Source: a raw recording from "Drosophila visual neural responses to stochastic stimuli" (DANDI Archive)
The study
The authors altered ion channel expression in single cell types of the Drosophila motion-detection circuit to ask how the timing of excitatory and inhibitory inputs relates to the speed tuning of the direction-selective T4 (light edges) and T5 (dark edges) neurons. T4 receives excitation from Mi1 and Tm3, and inhibition from Mi4 and CT1.

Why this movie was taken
It is one of many recordings collected to compare manipulated and control flies. Going by its label (T4T5_GC6f_Mi4), this female is a genetic control carrying the Mi4 driver with no manipulation. T4 and T5 in the optic lobe of the living fly express GCaMP6f (brighter when calcium rises), imaged by two-photon at 930 nm. Left: fluorescence at fixed contrast. Right: dF/F against each pixel's 25th percentile in this clip, -43.5% (black) to +477.7% (white). The clip covers 0 to 59.69 s, the first 780 of 12762 raw frames, 4 averaged per frame (195 frames, about 0.31 s apart, assuming 13 Hz), with 1 px smoothing. Visual stimuli were used in the session, but what was shown during this clip and when is not stored. Frames appear already motion-corrected, so black margins and jumps can occur; horizontal stripes or uniform flicker are probably stray stimulus light. Scale not recorded; orientation uncertain. The clip was not chosen for its content and may be uneventful.

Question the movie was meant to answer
Does calcium in T4 and T5 change during the session in this control fly, and if so where and when?

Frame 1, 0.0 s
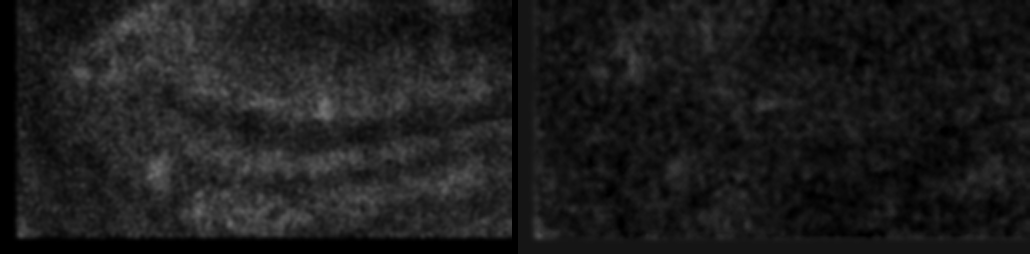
T4 and T5 are the cells with which the fly first computes the direction of visual motion, T4 for light edges and T5 for dark ones. From other work, T4 dendrites lie in medulla layer 10 and T5 dendrites in the lobula. Both send axons to the lobula plate, where terminals sort into four layers by preferred direction: front-to-back, back-to-front, up and down. T4 compares Mi1 and Tm3 excitation with Mi4 and CT1 inhibition arriving at slightly different places and delays, so motion the preferred way depolarizes the cell and opens calcium channels. GCaMP6f reports that calcium, somewhat slower than the voltage itself. Here Mi4 should be unaltered, so this fly shows the normal circuit against which shifted inhibitory timing is judged.

The stacked, curved bands of GCaMP6f-bearing neurites, separated by darker gaps, are probably lobula plate layers, though without orientation I cannot assign directions, or separate T4 from T5 axons that share a layer. The population is close to rest: dF/F is low nearly everywhere, with only faint patches toward the edges of the neuropil. The few brighter spots in raw fluorescence show little dF/F, so they probably reflect dense or strongly expressing neurites more than active ones.

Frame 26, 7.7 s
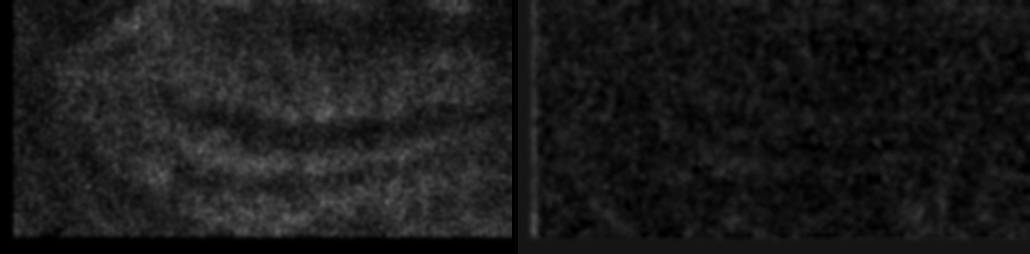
T4 and T5 stay near rest for these eight seconds, with no layer-wide calcium rise of the kind expected if strong motion in one direction were driving all the terminals of a layer. The faint patches seen at the start had gone by 1.2 s. That is fast enough for GCaMP6f to report calcium being cleared after a small response, but slight tissue movement could do the same.

One group of terminals is an exception: a small patch in the outermost visible band, opposite the curved end of the neuropil, is raised from 4.6 s, by less than half its resting fluorescence, and still faintly so now. Because it stays in one place for about three seconds, it could be a few neighbouring axons whose columns view the same part of visual space, with the rest unstimulated. It is weak, so I hold that loosely.

A thin oblique process beside the curved end shows briefly at 3.1 to 3.4 s without any terminal activity nearby, so slight focus shifts probably bring it into view.

Low resting calcium is probably normal here, since T4 and T5 are tuned to moving edges, T4 to brightness increments and T5 to decrements (PMC5582866). It does not show whether a stimulus was present.

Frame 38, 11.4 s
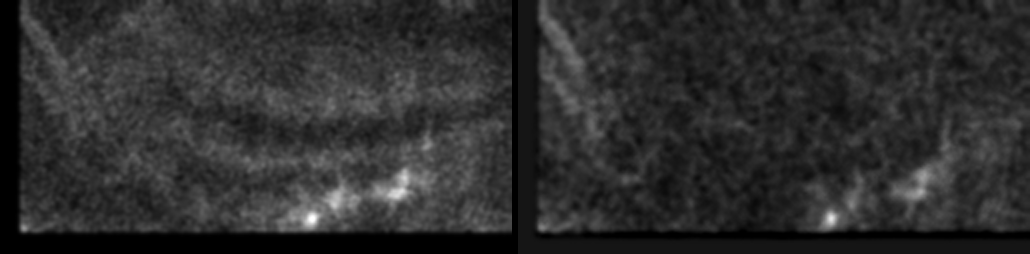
A subset of T4 and T5 terminals raises its calcium just as the background light reaching the detector begins to climb. From 8.0 s the background rises by about the same amount over bright layers and dark gaps, which labelled terminals could hardly do. It is probably stray light from a brightening stimulus, so T4, the light-edge cell, is the likelier source of this activity.

The response is almost all in the outermost visible layer, and it spreads away from the curved end. A small group brightens at 8.3 s, its neighbours along the layer join by 9.5 s, and by 10.8 to 11.4 s a second cluster farther on is strong, near the faint patch noted earlier. Because the lobula plate maps visual space, an edge entering view and crossing neighbouring columns in that layer's preferred direction would do this. The adjacent layers have no local response.

A weaker patch in an inner layer rises from 8.9 s and is gone by 10.8 s, perhaps a brief response in cells tuned to another direction.

The thin arc near the curved end, then the oblique line at 11.4 s, are less certain: they could be active neurites, but tissue movement, suggested by the large alignment jump at 10.8 s, could bring processes into focus.

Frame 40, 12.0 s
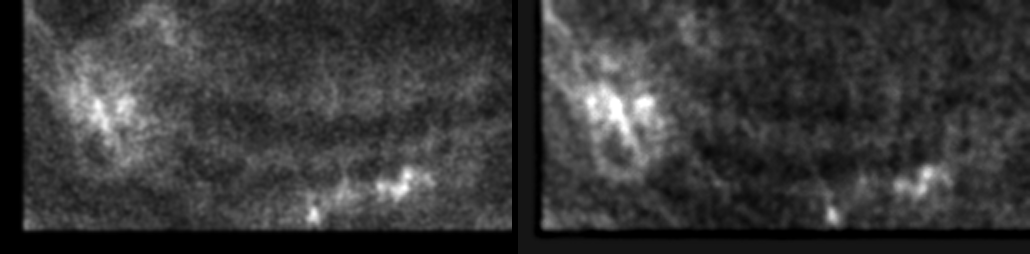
A second group of T4 and T5 neurites, at the curved end of the neuropil, is now strongly active. Calcium there goes from near rest to among the highest dF/F in view within about 0.6 s: mottled patches by 11.7 s, then a bright streak flanked by two compact spots at 12.0 s, some of it further into the neuropil. That rise is fast but within reach of GCaMP6f. The streak is probably a neurite or small axon bundle and the spots its neighbours' terminals or branches, perhaps columns viewing another part of visual space.

The outermost-layer clusters stay bright and in place, and no comparable local response appears in the layers between. The background is still climbing evenly everywhere, so stray light cannot account for a burst confined to one region, while it does fit a stimulus still brightening. The tissue has shifted by a few micrometres at most, judging by the layers, and the oblique line and arc bordering this region may be processes brought into focus by that shift.

The other outermost-layer clusters became active up to three seconds earlier, so one moving stimulus could have reached the two sites in turn.

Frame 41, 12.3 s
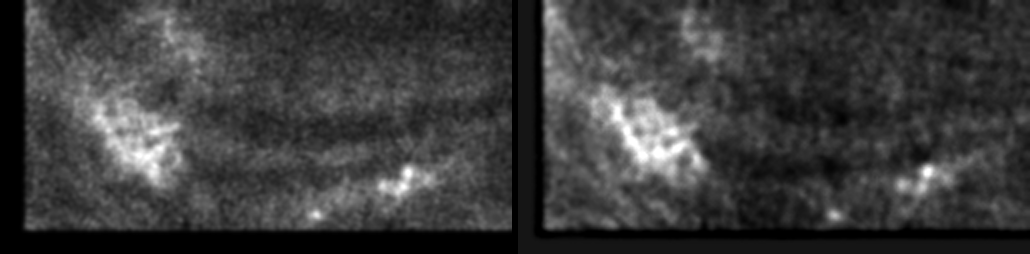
The T4 and T5 activity at the curved end moves on around the bend of the neuropil, toward the outermost layer. In about 0.3 s the streak gives way to a mesh of bright strands and spots beyond its inner end, and the two spots flanking it fade. The mesh probably consists of branches and swellings of several neighbouring cells, with the dark holes being unlabelled or inactive processes.

The layers farther back do not shift between 12.0 and 12.3 s, so tissue movement is a poor explanation for this displacement. Neighbouring columns recruited in turn, as an edge crosses their part of visual space, fits better. The fine pattern changes because different terminals are now active. The first ones dim quickly for GCaMP6f, so a small change in focus may still sharpen the handover.

Farther along the outermost layer, the terminals nearer the curved end weaken and the farther cluster stays bright but patchier. The new activity is therefore approaching a stretch of layer whose own terminals were driven earlier. The layers between show no local rise above the evenly raised background.

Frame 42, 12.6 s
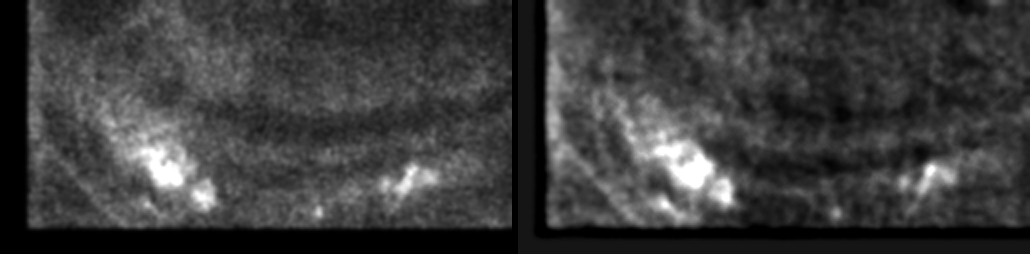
The T4 and T5 activity continues along the bend and is now concentrated in a compact, very bright mass at the end nearer the outermost layer, while the strands it has left behind dim. This is the third successive step in the same direction since 11.7 s. A steady advance of this kind fits terminals of neighbouring columns being driven one after another, each losing calcium as the next gains it.

The layers as a whole have shifted slightly, their largest displacement so far, and the thin oblique process along the neuropil edge is visible again, so the tissue is moving too. The active front travels several times farther in the same 0.3 s than the layers do, so this movement cannot account for it, though it may inflate dF/F or change which strands are sharp. Two compact spots flank the mass, probably neighbouring terminals.

In the outermost layer, the farther cluster stays bright but now looks like a short branched neurite, while the nearer spot keeps fading. The intervening layers have no local response of their own.

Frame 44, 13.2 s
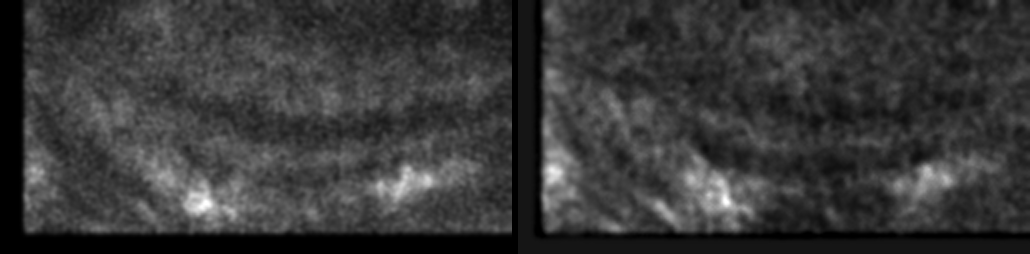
The T4 and T5 response is passing from the curved end into the outermost layer, and the terminals behind it are losing calcium. By 12.9 s the deeper strands have nearly returned to rest and the bright mass has shrunk to a compact core, while the adjacent spot on the side toward the outermost layer brightens. By 13.2 s the core has faded further and the remaining activity is a mottled patch with one small bright point at that leading side. Falls of this size over 0.3 to 0.6 s are within reach of GCaMP6f as calcium is pumped out and buffered. The late-peaking spot fits columns reached later by the same stimulus.

The layers are drifting back toward their earlier position during these frames, so some blurring may come from focus.

The far outermost-layer cluster weakens only a little and outlasts its nearer neighbour, which is essentially gone. A new patch at the field's edge beyond the curved end rises from 12.9 s, perhaps other terminals becoming active, or tissue moving into view. The intervening layers have no local response. The even background light, which had climbed since 8.0 s, has levelled off.

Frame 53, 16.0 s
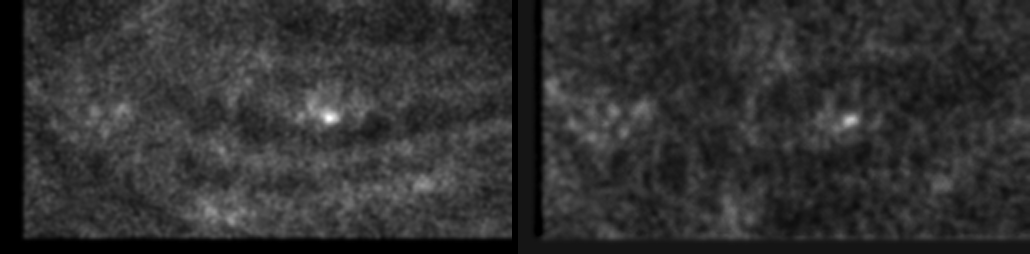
The advancing T4 and T5 response ends in the outermost layer, and several groups then settle at low, steady calcium. Terminals a step farther along that layer peak at 13.5 s and fall to a faint patch by 14.2 s, completing an advance from the curved end that took about two seconds. The farther outermost-layer cluster outlasts them: still bright at 14.2 s, it shrinks to a small spot by 15.1 s and is barely raised now, a slower decline in place that fits GCaMP6f reporting calcium clearance.

A weak patch remains at the curved end from about 14.5 s, and a compact spot beside the dark gap between inner layers appears by 13.8 to 14.2 s, then holds at roughly twice its resting fluorescence. The spot is among the brightest places in the resting tissue, so it is probably a dense or strongly expressing neurite. The layers were still returning to position when it appeared, so refocusing may have helped. Its steady level since then could equally be sustained calcium, as the stray light also stays high.

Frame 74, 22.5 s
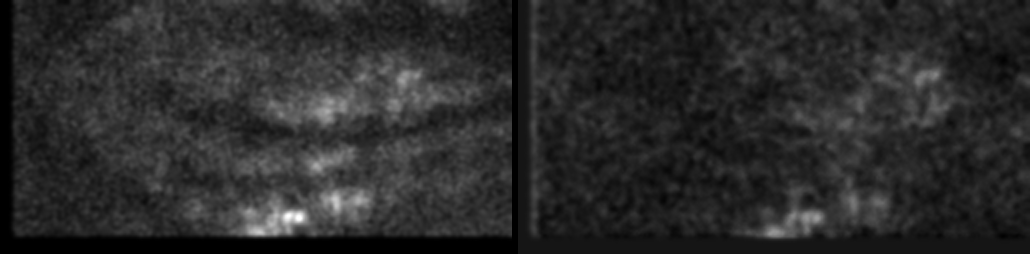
T4 and T5 move from a long, nearly stationary pattern of calcium to a new round of activity as the stray light begins to fall. A patch of terminals across the dark gap from the outermost layers rises gradually from about 16.6 s, is strongest near 20 s and fades by 22.5 s. The curved-end patch brightens alongside it and fades by about 20.5 s. These groups keep their places for seconds while the background light is high and nearly steady, which suggests sustained drive to fixed columns rather than moving edges.

The background starts falling from 21.2 s, and new terminals are recruited from 21.8 s, before the old pattern has gone. By 22.5 s two adjoining clusters in the outermost layer are raised, more weakly a strip in the next layer, and a broad patch beyond the gap, further from the curved end. A darkening stimulus would favour T5, the dark-edge cell, though nothing here labels the two types separately. Similarly placed rises across several layers could be cells of different preferred directions sharing one region of visual space.

The compact neurite spot dims gradually to 21.5 s, then gives way to a diffuse patch. The layers keep their positions, which makes focus a less likely cause.

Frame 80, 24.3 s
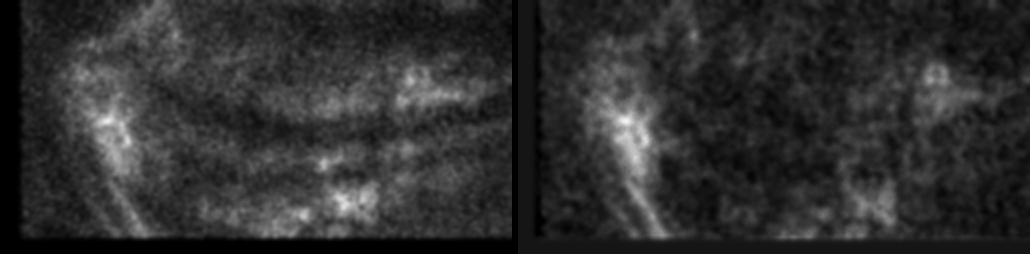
T4 and T5 terminals in the outermost layer hand activity along the layer, away from the curved end, while a separate response starts at the curved end itself. In the outermost layer the cluster farther from the curved end strengthens to 23.4–24.0 s as its nearer neighbour fades by 24.3 s. The patch beyond the gap shifts the same way and becomes more compact. The outermost shift has the same direction as at 8.3–11.4 s, but the stray light is now falling instead of rising, so this could be T5 following a dark edge where T4 had followed a light one.

The curved-end response opens like the one near 12 s, about 12.3 s later and in much the same place: thin paired lines and the oblique line at 24.0 s, then a bright mass above the lines at 24.3 s. Such a close repeat, with calcium reaching similarly high dF/F, favours activity in the same region over chance movement. The layers do shift slightly, after an alignment jump at 23.4 s, so the thin lines may be axon bundles or sheath entering focus. Movement and activity could share a cause if the fly reacted to what it saw.

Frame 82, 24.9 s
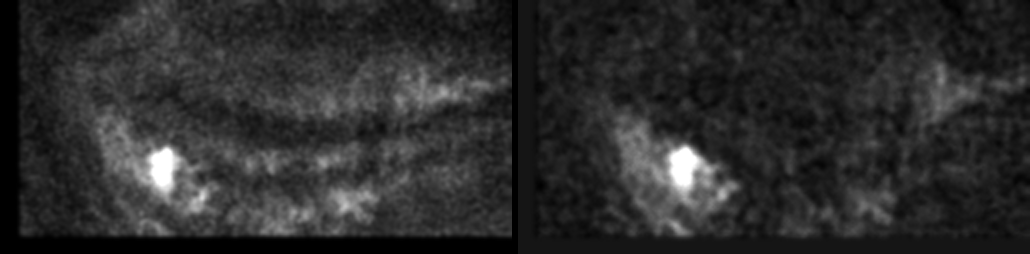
The T4 and T5 response advances around the bend toward the outermost layer, repeating the path taken at 12.3–12.6 s. The first mass fades as a very bright, compact structure peaks beside it, and by 24.9 s the activity has lengthened toward the outermost layer, with small spots beyond it. The layers move back only slightly during this step, much less than the active front, so neighbouring columns driven in turn explain the change better than tissue passing through focus. The same place can be picked out as a bright blob in resting frames, so the compact structure is probably a strongly labelled terminal or neurite cluster already in the plane, now filled with calcium. The change from paired lines to a short curved fragment may still reflect focus.

The same route in the same direction while the stray light falls, where it rose the first time, is what a light edge and then a dark edge crossing the same columns would produce, through T4 and then T5 terminals sharing a layer.

The distant terminals decline modestly in place, and the patch beyond the gap loses its compact upper spot, as expected if calcium is clearing after their response.

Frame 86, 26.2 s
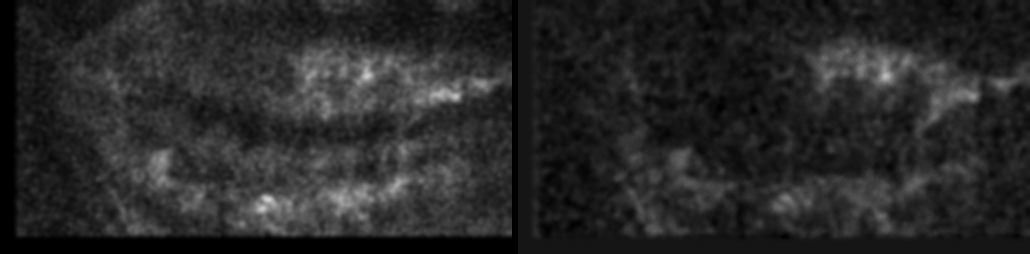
T4 and T5 activity leaves the curved end and continues among terminals farther along the neuropil. The compact structure dims in place to near rest by 26.2 s, its neighbour toward the outermost layer having peaked slightly later, at 25.2 s. At 25.8 s a compact spot appears still farther along the outermost layer, with a weak strip beyond it, so the advance from the curved end reaches this layer as the first one did at 13.5 s. The smooth decline behind it fits calcium clearance reported by GCaMP6f.

Beyond the dark gap, the distant patch stays raised while a small new spot appears nearer the curved end at 25.8 s. By 26.2 s a broad, mottled patch fills much of the space between them, as if many neighbouring columns were recruited within about 0.3 s. Its position is roughly in line with the active stretch of the outermost layer, which fits several layers sharing one stimulated part of visual space, while the stray light continues to fall.

The thin lines returning at 25.8 s suggest a slight focus shift.

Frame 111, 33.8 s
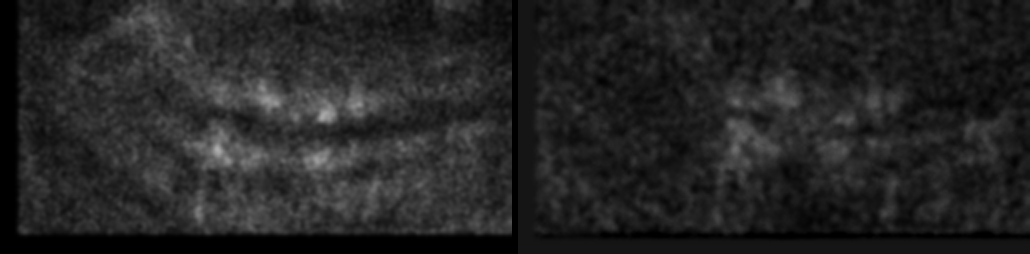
T4 and T5 return to rest and then respond in a different set of terminals, in a sequence running toward the curved end. The patch beyond the dark gap and the raised outermost layer lose most of their calcium by 27.4 s, leave a faint remnant at 28.6 s and are quiet by 30.2 s. The stray light reaches its low level over the same period and the layers hold their places, so the decline fits drive ending and calcium clearing.

The background starts to climb again at 32.3 s. At 32.9 s a compact group in the layer along the far side of the gap lights up, and by 33.2 s it is a bright row of terminals at nearly three times resting fluorescence. That row fades as activity moves toward the curved end, and by 33.8 s weaker clusters lie on both sides of the gap. The layers move by no more than a pixel or so, which makes focus an unlikely cause. Returning light would favour T4, and the opposite order from the outermost-layer sequences suggests cells preferring another direction.

The outermost layer stays near rest, its banding paler mainly because of the added background. Two thin processes crossing the layers are probably axons.

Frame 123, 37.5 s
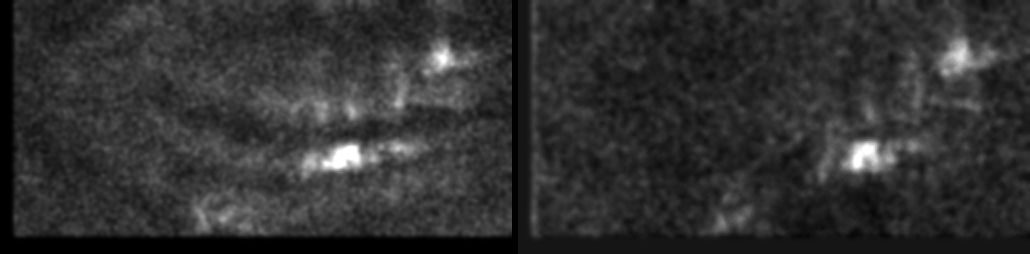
T4 and T5 activity finishes its advance to the curved end, then a different set of terminals builds a stronger, steadier response. The 33.8 s clusters have mostly faded by 34.5 s, when a compact group in the layer below the gap, nearer the curved end, is raised. By 35.1 s that gives way to a thinner strip farther round the bend, gone by 35.7 s. With the layers almost still, columns driven in turn by motion across visual space explain this better than a focus shift. It runs opposite to the 12 and 24 s advances and lies in the layer bordering the gap rather than the outermost one, as expected if adjacent layers prefer different directions.

From about 35.4 s, terminals in that layer farther back climb, followed within half a second by a compact group well beyond the gap. The first reaches its peak near 36.9 s and the second near 37.5 s, both in place, among the clip's best evidence for real calcium entry. The stray light is still rising, so a shared visual cause is likely. GCaMP6f is probably summing repeated or sustained drive. A weaker outermost-layer group joins by 37.5 s.

Thin processes near the distant group at 37.5 s may be its axons.

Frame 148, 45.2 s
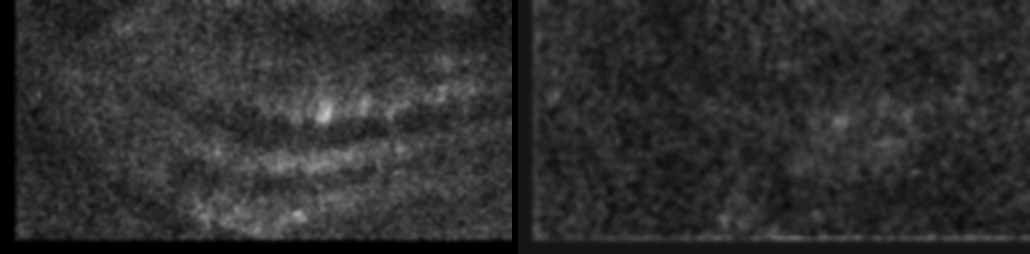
T4 and T5 sustain calcium in a few fixed groups of terminals for several seconds, then lose it at different times. The distant group beyond the gap stays near its peak to 40.3 s, is still strong at 41.5 s, then falls to less than half by 42.5 s and to about a third by 44.0 s. The cluster bordering the gap declines more slowly and is still clearly raised at 44.0 s. A weaker outermost-layer group nearer the curved end is strongest around 38.8 s, while the compact spot across the gap brightens abruptly at 41.5 s. GCaMP6f normally decays faster than this, so continuing input probably maintained the calcium, and the staggered changes suggest separate drive to each group.

The stray light is high and almost constant from 38.5 s to 44 s, as it was during the steady pattern of 14–21 s. Both may be responses that outlast the moving edge while the stimulus stays bright, though which inputs would hold them up is unknown.

By 45.2 s all but the weakly raised spot are close to rest. The layers have hardly moved, so this last drop is more likely calcium clearance than tissue leaving focus. The thin processes come and go while the groups persist, so focus or brief axonal calcium could explain those.

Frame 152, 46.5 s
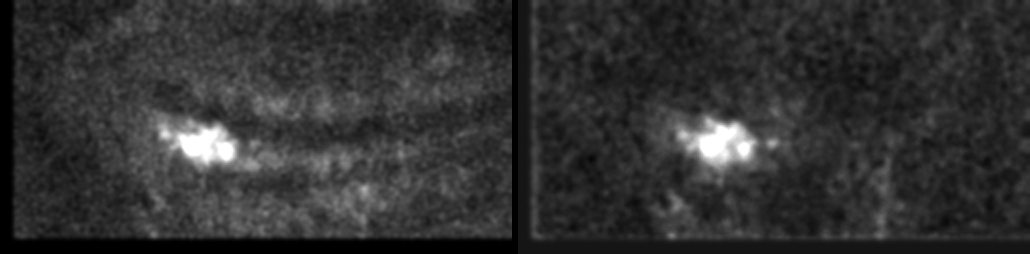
T4 and T5 terminals in one layer bordering the dark gap are recruited in sequence toward the curved end, producing one of the strongest responses so far. A short stretch of neurites rises at 45.5 s. By 45.8 s separate spots, probably terminal swellings, lie farther along the layer, and by 46.2 to 46.5 s a dense, very bright cluster has formed there and is still extending while the stretch that led fades. Across the gap, a weaker group at a roughly similar position shifts the same way, then dims by 46.5 s.

This repeats the advance of about 12 s earlier, in the same layer and direction, at roughly three times the dF/F. The first came as the stray light rose and this one as it begins to fall, so T4 terminals may have followed a light edge then and T5 terminals a dark one now. The layers move by no more than a pixel, so motion crossing neighbouring columns' views fits far better than a focus change, and the concentration in one layer suggests cells sharing a preferred direction.

Faint processes crossing other layers from 45.8 s could be axons carrying calcium or entering focus.

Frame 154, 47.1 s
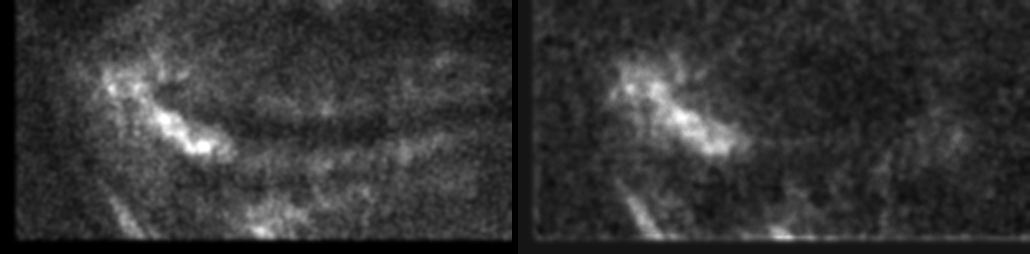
The T4 and T5 activity keeps advancing along its layer and reaches the curved end, while the terminals recruited first begin to lose calcium. By 46.8 s the compact cluster has lengthened into a strip with a second bright core ahead of the first. By 47.1 s the front has spread into a weaker mesh around the blind end of the dark gap, and the rear cluster has dimmed markedly. The steady direction, with overlap between old and new positions, strengthens the case for neighbouring columns driven in turn. The fall is within reach of GCaMP6f decay, though the mesh may mix branches from more than one layer.

A small group in an outer layer, at the field's edge, rises by 46.8 s and weakens slightly by 47.1 s, perhaps cells with another preferred direction.

Parallel thin lines at 46.8 s become one thick oblique process at 47.1 s, as activity reaches the curved end. Similar lines accompanied the earlier curved-end bursts. The layers are displaced by no more than a pixel here, so the process could be an axon bundle carrying calcium to these terminals, although a small change in depth could also bring it into focus.

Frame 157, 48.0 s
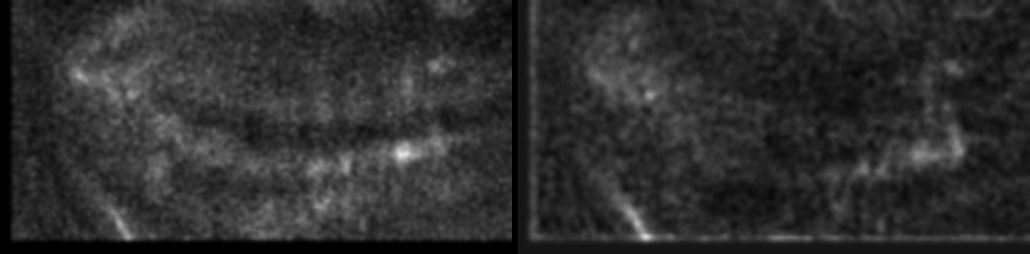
The T4 and T5 terminals that carried the advancing response lose most of their calcium along the whole strip within about 0.9 s, as activity begins again farther back in what looks like the same layer. The bright strip dims roughly in place, steeply by 47.4 s and to near rest by 48.0 s, in keeping with drive ending and GCaMP6f decaying. At the curved end, a compact spot at the tip and a patch around the bend appear at 47.4 s, then fade too. They are probably the last columns recruited.

Far from the curved end, the layer bordering the gap rises steadily from 47.4 to 48.0 s. Terminals there also rose after the earlier advance, from 35.4 s, so both stages of that sequence return in order about 12 s later, which again points to a repeated visual stimulus. Thin processes crossing the gap there may be axons.

The oblique process peaks at 47.4 s, about 0.6 s after the brightest terminals, and is declining by 48.0 s. That lagging rise and fall, with the layers nearly still, could be calcium in axons serving the curved end, but a process moving through focus remains possible.

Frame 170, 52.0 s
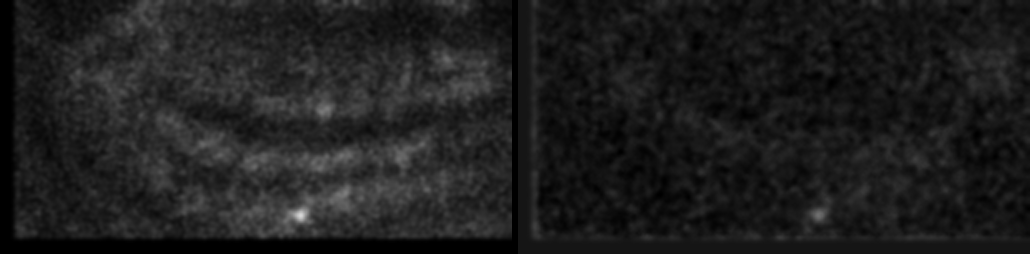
T4 and T5 lose most of their calcium over these four seconds, after one more local response in the layer bordering the dark gap. Its far group of terminals stays bright to 48.6 s, when a stretch nearer the curved end also strengthens. The far group then dims first, so by 49.8 s the balance has shifted toward the curved end, as in the 46 s advance but without travelling further. A short branch into the next layer away from the gap, aligned with the nearer group, could be cells of another preferred direction viewing the same part of space, or a crossing axon.

A separate patch nearer the curved end, in that next layer, peaks at 49.2 s and largely fades by 49.8 s, perhaps a brief drive to a few columns. Both groups decline with the banding intact, which favours calcium clearance. The stray light drops steeply from 48.3 to 50 s and is close to its low level by 52.0 s, so the responses fade as the stimulus finishes darkening.

One compact spot, clear from 49.8 s, outlasts them at modest dF/F. It could be a strongly labelled neurite in focus or a terminal with lingering calcium. The oblique process fades to a weak line and then disappears.

